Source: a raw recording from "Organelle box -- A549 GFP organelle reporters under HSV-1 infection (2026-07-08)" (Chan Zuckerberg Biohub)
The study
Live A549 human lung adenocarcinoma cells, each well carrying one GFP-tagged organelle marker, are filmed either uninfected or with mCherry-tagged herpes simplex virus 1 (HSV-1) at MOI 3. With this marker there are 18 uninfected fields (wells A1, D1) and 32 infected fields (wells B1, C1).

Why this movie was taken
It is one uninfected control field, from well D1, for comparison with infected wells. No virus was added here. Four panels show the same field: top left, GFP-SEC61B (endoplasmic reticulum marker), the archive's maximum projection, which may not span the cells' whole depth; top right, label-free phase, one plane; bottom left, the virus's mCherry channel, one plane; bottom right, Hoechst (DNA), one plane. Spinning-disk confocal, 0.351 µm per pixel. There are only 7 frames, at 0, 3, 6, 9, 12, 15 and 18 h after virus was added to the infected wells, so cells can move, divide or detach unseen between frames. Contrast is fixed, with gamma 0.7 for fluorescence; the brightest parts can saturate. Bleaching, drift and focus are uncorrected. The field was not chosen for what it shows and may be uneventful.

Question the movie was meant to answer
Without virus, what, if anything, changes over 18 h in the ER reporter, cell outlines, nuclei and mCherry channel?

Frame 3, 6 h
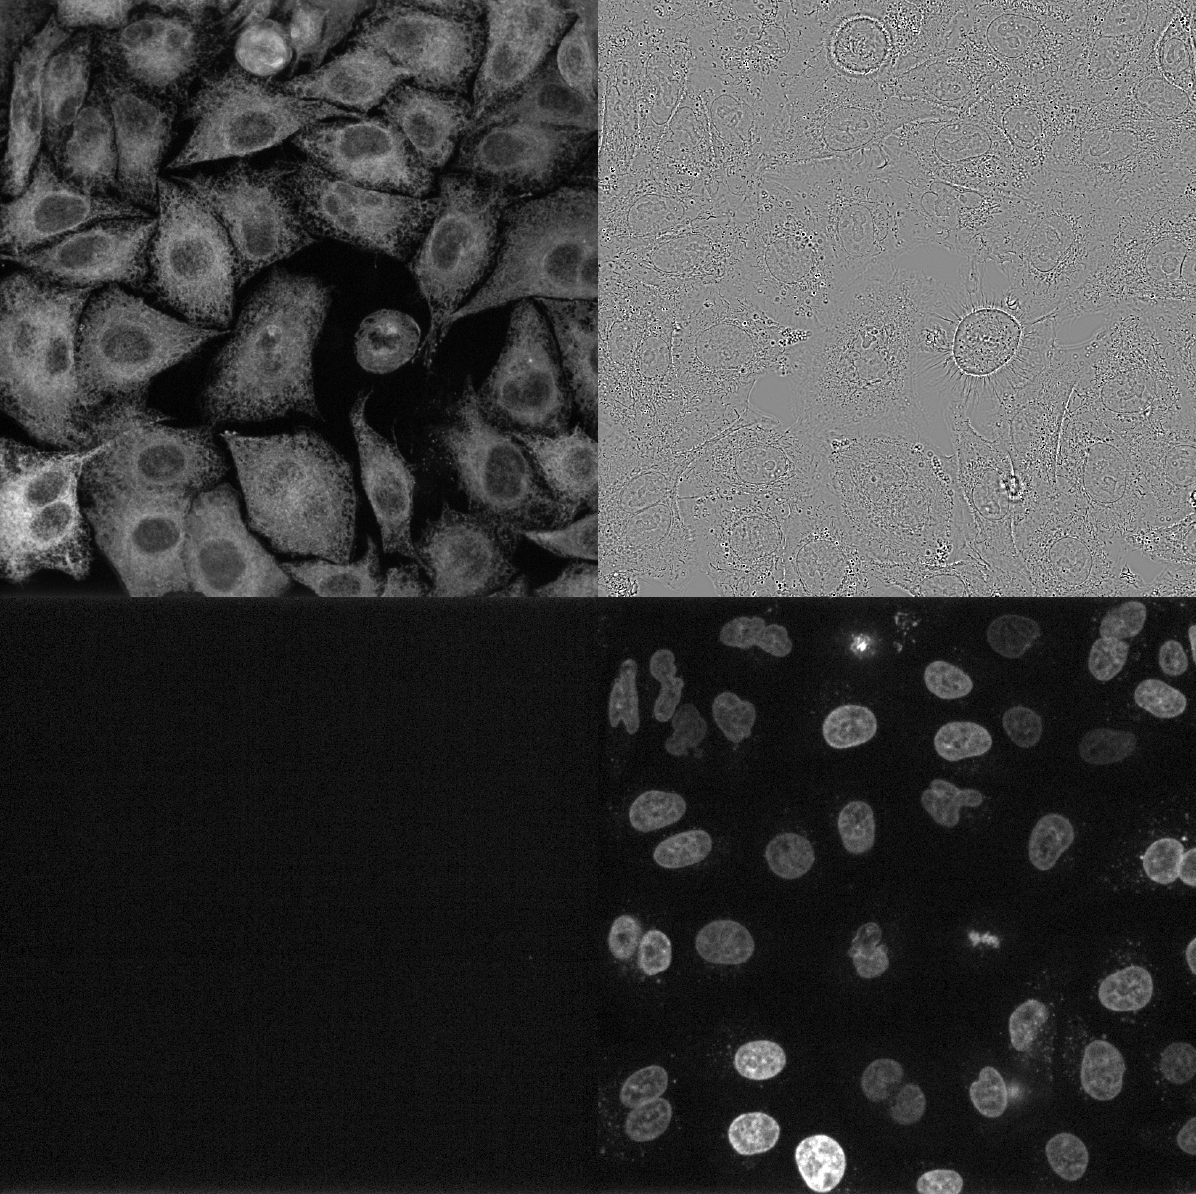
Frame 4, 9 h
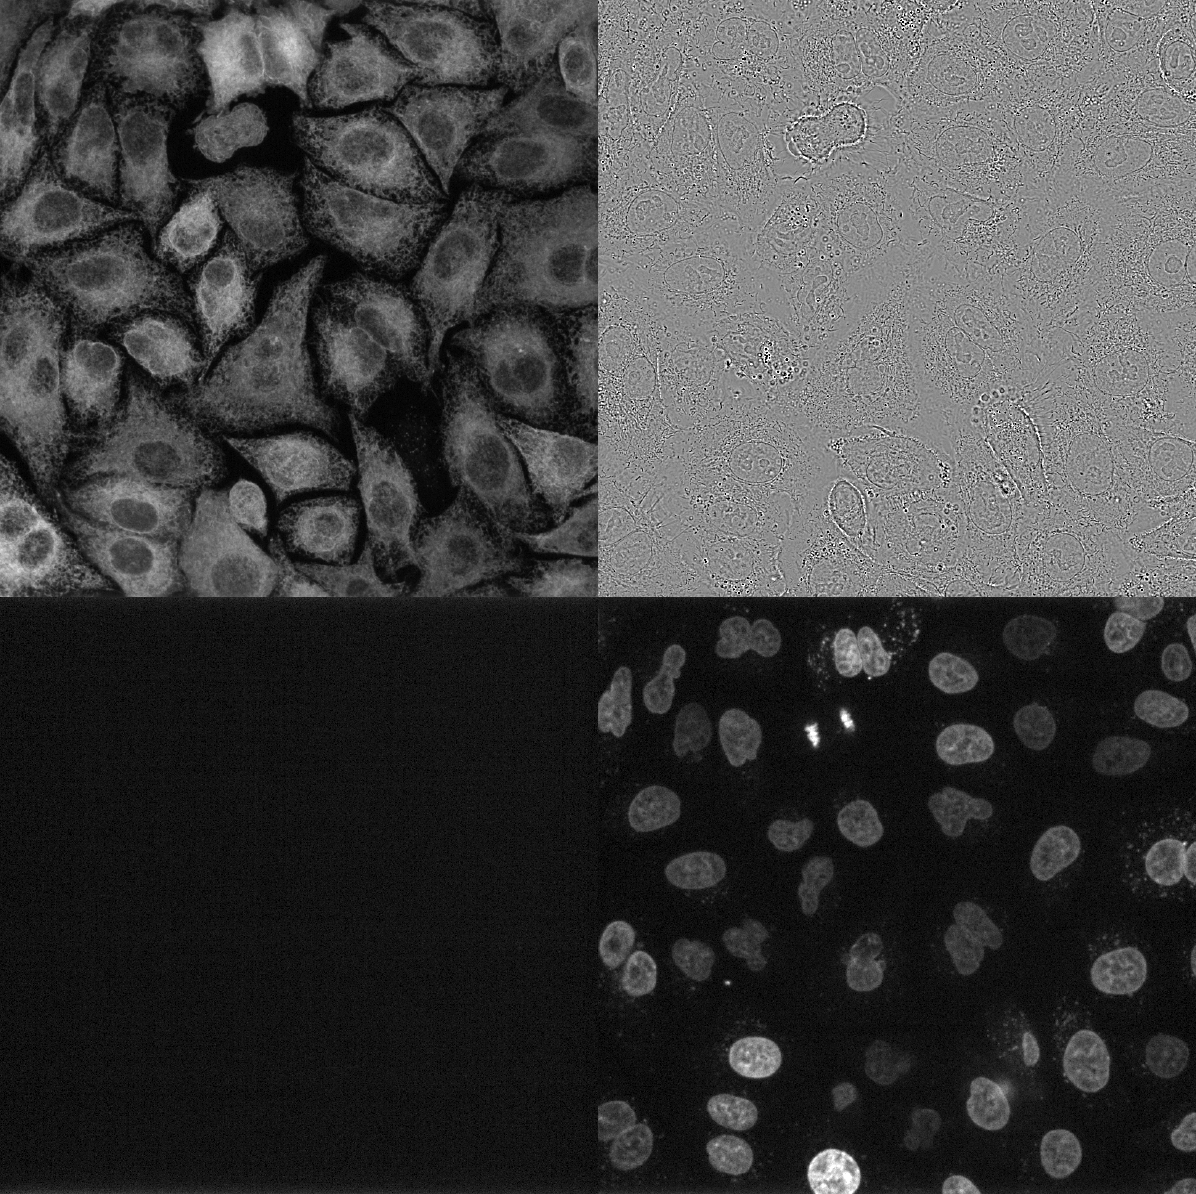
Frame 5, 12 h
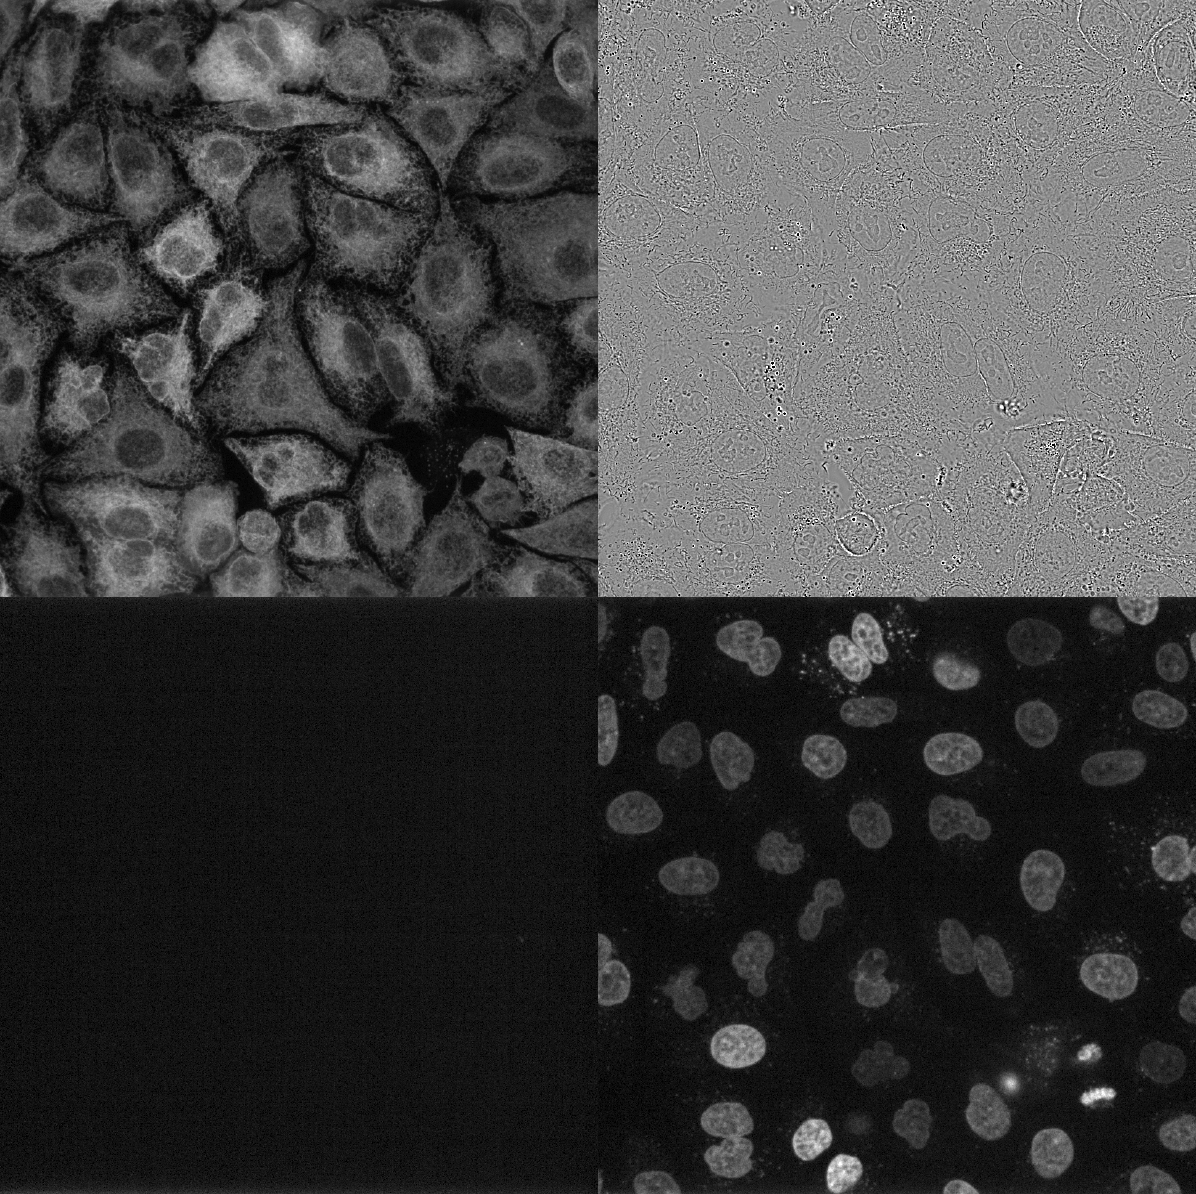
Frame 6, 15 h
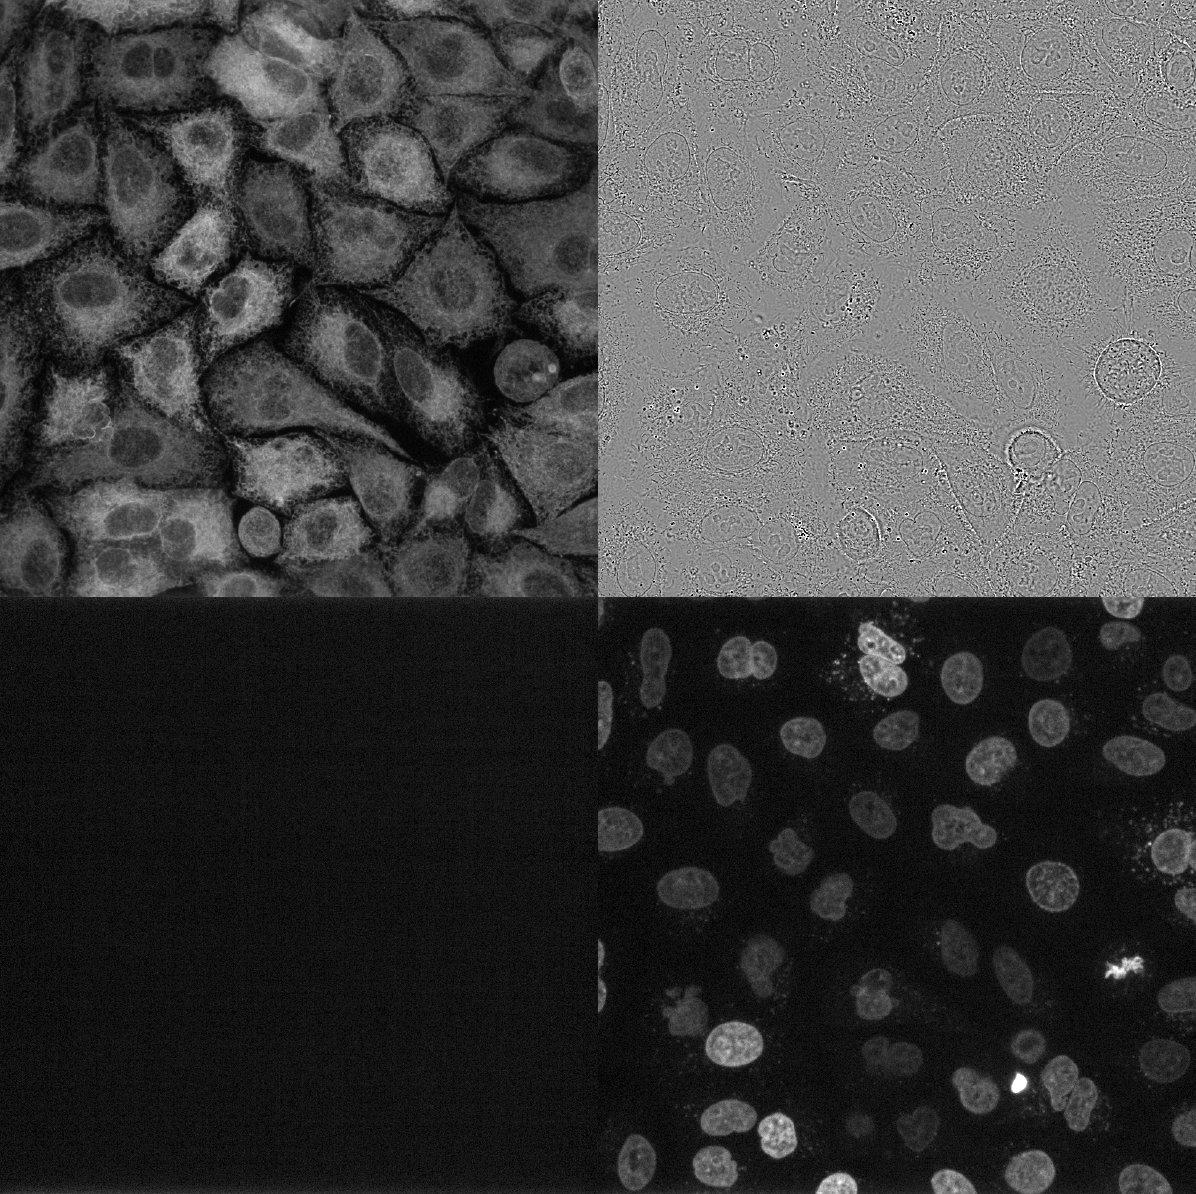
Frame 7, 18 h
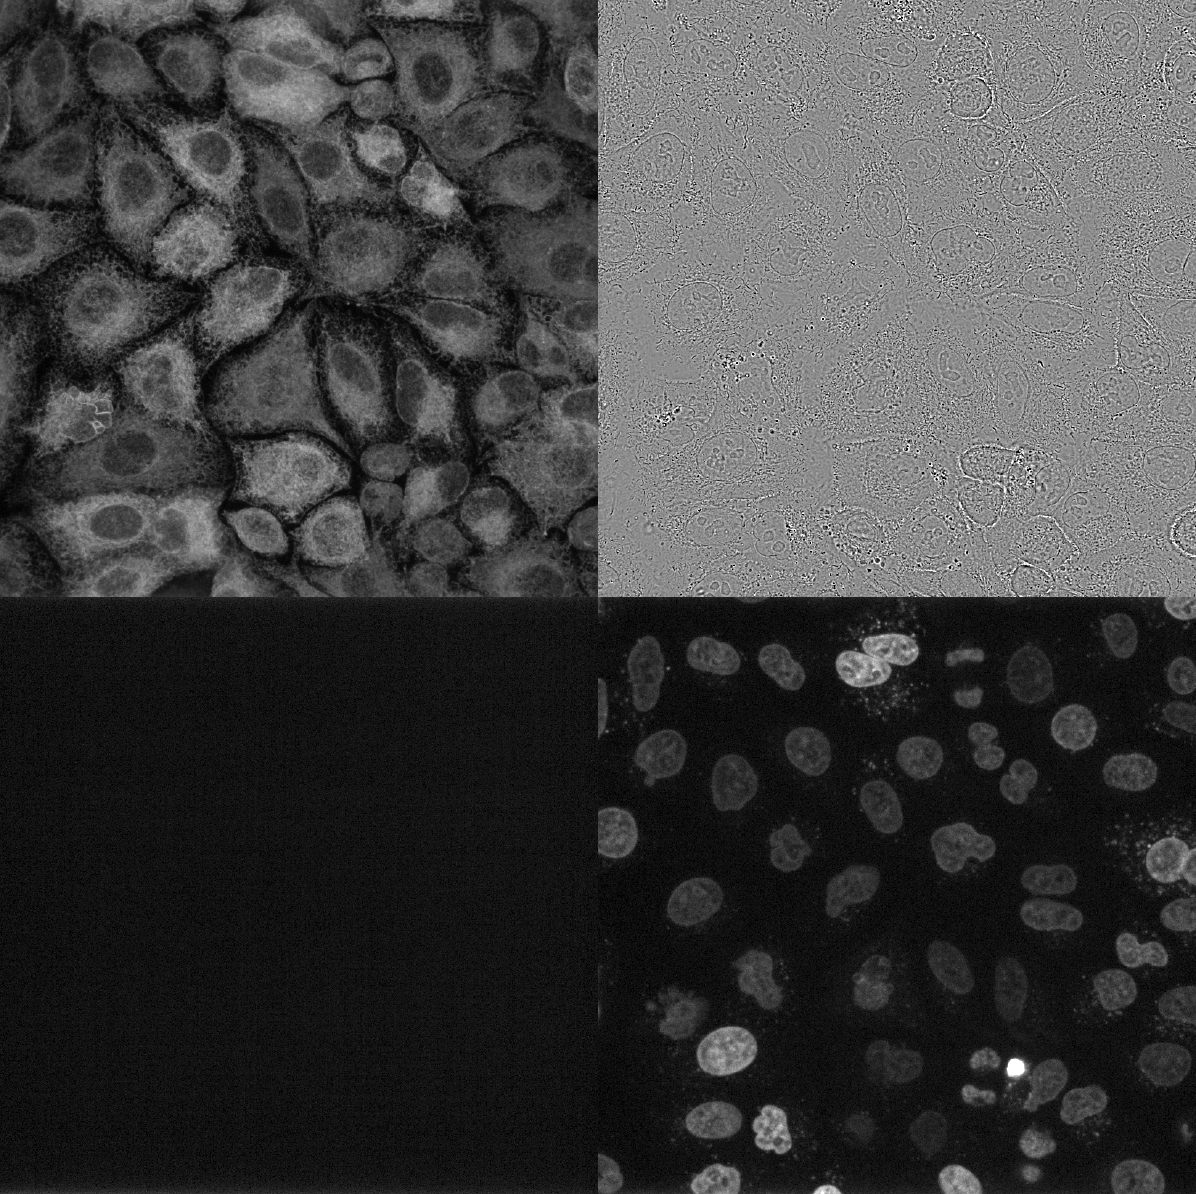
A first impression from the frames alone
One cell is replaced by three, and the tiny one survives and later spreads. Seen: one cell with two nuclei or lobes at 6 h is replaced by three cells at 9 h. The smallest is round at 12 and 15 h and has become a spindle with a nuclear outline at 18 h. Known: cells with extra centrosomes can divide multipolarly, and most progeny with severely unbalanced chromosomes die. Inference: this could be a tripolar division in which a cell with little DNA stayed attached for at least 9 h and restored its adhesion late. The division itself fell between frames, so a squeezed-in neighbour or two separate divisions remain possible.

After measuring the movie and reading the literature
A two-nucleus cell gives way to three cells
In an uninfected culture, one large lung cancer cell with two nuclei is replaced within three hours by three cells of unequal size, the smallest still present nine hours later, which fits a three-way division of a kind already filmed in this cell line, although the division itself fell between frames.

What cannot be tested comes first. The division fell between frames, there is no spindle marker, and Hoechst is one plane, so a tripolar mitosis and the smallest cell's DNA content are inferred or unknown. All claims concern one event.

What is seen: a large flat A549 cell keeps two separate nuclei from 0 to 6 h. At 9 h three cells, each with Hoechst signal, occupy her place, and all three persist in 4 of 4 frames. Their outlines lie 100%, 93% and 71% within hers; they hold 84% of her ER signal; the smallest has about a tenth of her area. I then tested whether a neighbour had moved in: 7 of 7 nuclei listed within 150 px at 6 h are found again at 9 h, one as an ordinary pair, and none is a candidate for the small cell. The two larger successors have multilobed nuclei, whereas an ordinary division in the same movie gives two smooth, equal ones.

Tripolar division of a binucleate, presumably tetraploid, cell explains this best (about 85%). Against it: the small cell lies 29% outside the old outline, its nucleus is 2.6 times brighter than its sisters at 9 h, and a third of the Hoechst is not recovered in one plane. By 15-18 h its brightness matches theirs. A floating cell landing, or a four-way division with fusion, remains possible.

The small cell's outline grows from 161 to 231 µm2. It is elongated at 9 h, round at 12 and 15 h, a spindle at 18 h. Re-spreading is a fair description of the last step; restored adhesion is untested. 'Little DNA' is not supported, because a sister's sum changed more than twofold from frame to frame.

Artefact: splicing or drift could not make this (shift <0.7 px from 6 to 9 h). The GFP maximum projection could overlay a floating cell, or hide depth, and inflates the small cell's signal where it overlies a neighbour; it cannot by itself create three bodies that each have a nucleus in the single Hoechst plane. The 3 h sampling is what hides the mechanism.

No second one-to-three event was seen by eye in 0 of 5 other movies, though 1 of 3 uninfected ones has a mitosis with three chromosome masses. The record reports nothing. The nearest paper, PMC9560164, already tracks tripolar division in A549; binucleate bronchial cells dividing in three, uneven DNA and surviving daughters are also in print. The finding is real, well read, and ordinary.

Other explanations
1. Bipolar division plus a small cell arriving, about 8%. For: T overlies a neighbour, lies partly outside the outline and is brighter in Hoechst at 9 h. Against: 0 of 7 nearby nuclei is missing and none is T-sized at 6 h; T's later Hoechst matches A and B. A floating cell outside the imaged depth cannot be excluded.
2. T as a third product of the neighbour at (536,154), which also divided in this interval, <2%. Against: its two daughters are 181-248 in Hoechst while T falls to 49-62, and they lie over 100 px away.
3. Four-way division with two products fused, or division followed by fragmentation of one daughter, about 5%. For: A stays two-lobed; re-fusion is described in print. Against: nothing direct; it remains open.
4. T is a bleb or dying fragment, <2%. Against: Hoechst body in 4 of 4 frames, ER texture, growing outline.
5. Splice, drift, projection or display, <1%: see full report.

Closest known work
Nearest: PMC9560164 (opened, passages). Long-term tracking of A549 cells with tripolar and tetrapolar divisions as event classes (stills in Figure 1 supplement 1 by caption, not viewed); division, sibling fusion, then multipolar division is its main route; 3.2-3.6% of multipolar progeny survive. Same: cell line, three-way division, plausible binucleate precursor. Differs: no ER reporter; its survival measure is long-term, ours 9 h. What is left as new: only the shape history of one very small daughter.
PMC5355243 (opened, passages): binucleate bronchial cell dividing into three daughters with unequal chromosomes; asbestos study.
PMC2289843 (opened, passages): uneven DNA among multipolar daughters.
PMC13325660 (opened, passages): spontaneous tripolar mitosis in MCF10A, 99.4% survive >24 h or to next mitosis.
PMC3382600 (opened, passages): viable, unequal daughters under confinement.
PMC3071733, PMC4891019, PMC6721694 (opened, passages): multi-daughter divisions and fates after chrysotile or heat.
PMC3208627 (abstract only).

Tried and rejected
Automatic Hoechst thresholding merged nuclei and GFP watershed leaked; replaced by discs and hand outlines. DNA conservation from summed Hoechst: rejected, single plane and over twofold swings. My earlier wording that neighbours are mostly 2-10 times brighter was wrong: 5-10 of 32 nuclei are dimmer than the mother's, and the 7 nearby ones are about 1.2 to 6 times as bright; dim Hoechst is weak evidence of descent at 6-9 h. field_A_1_4 as a clean positive control: rejected, identity uncertain. Survival beyond 18 h is untestable.

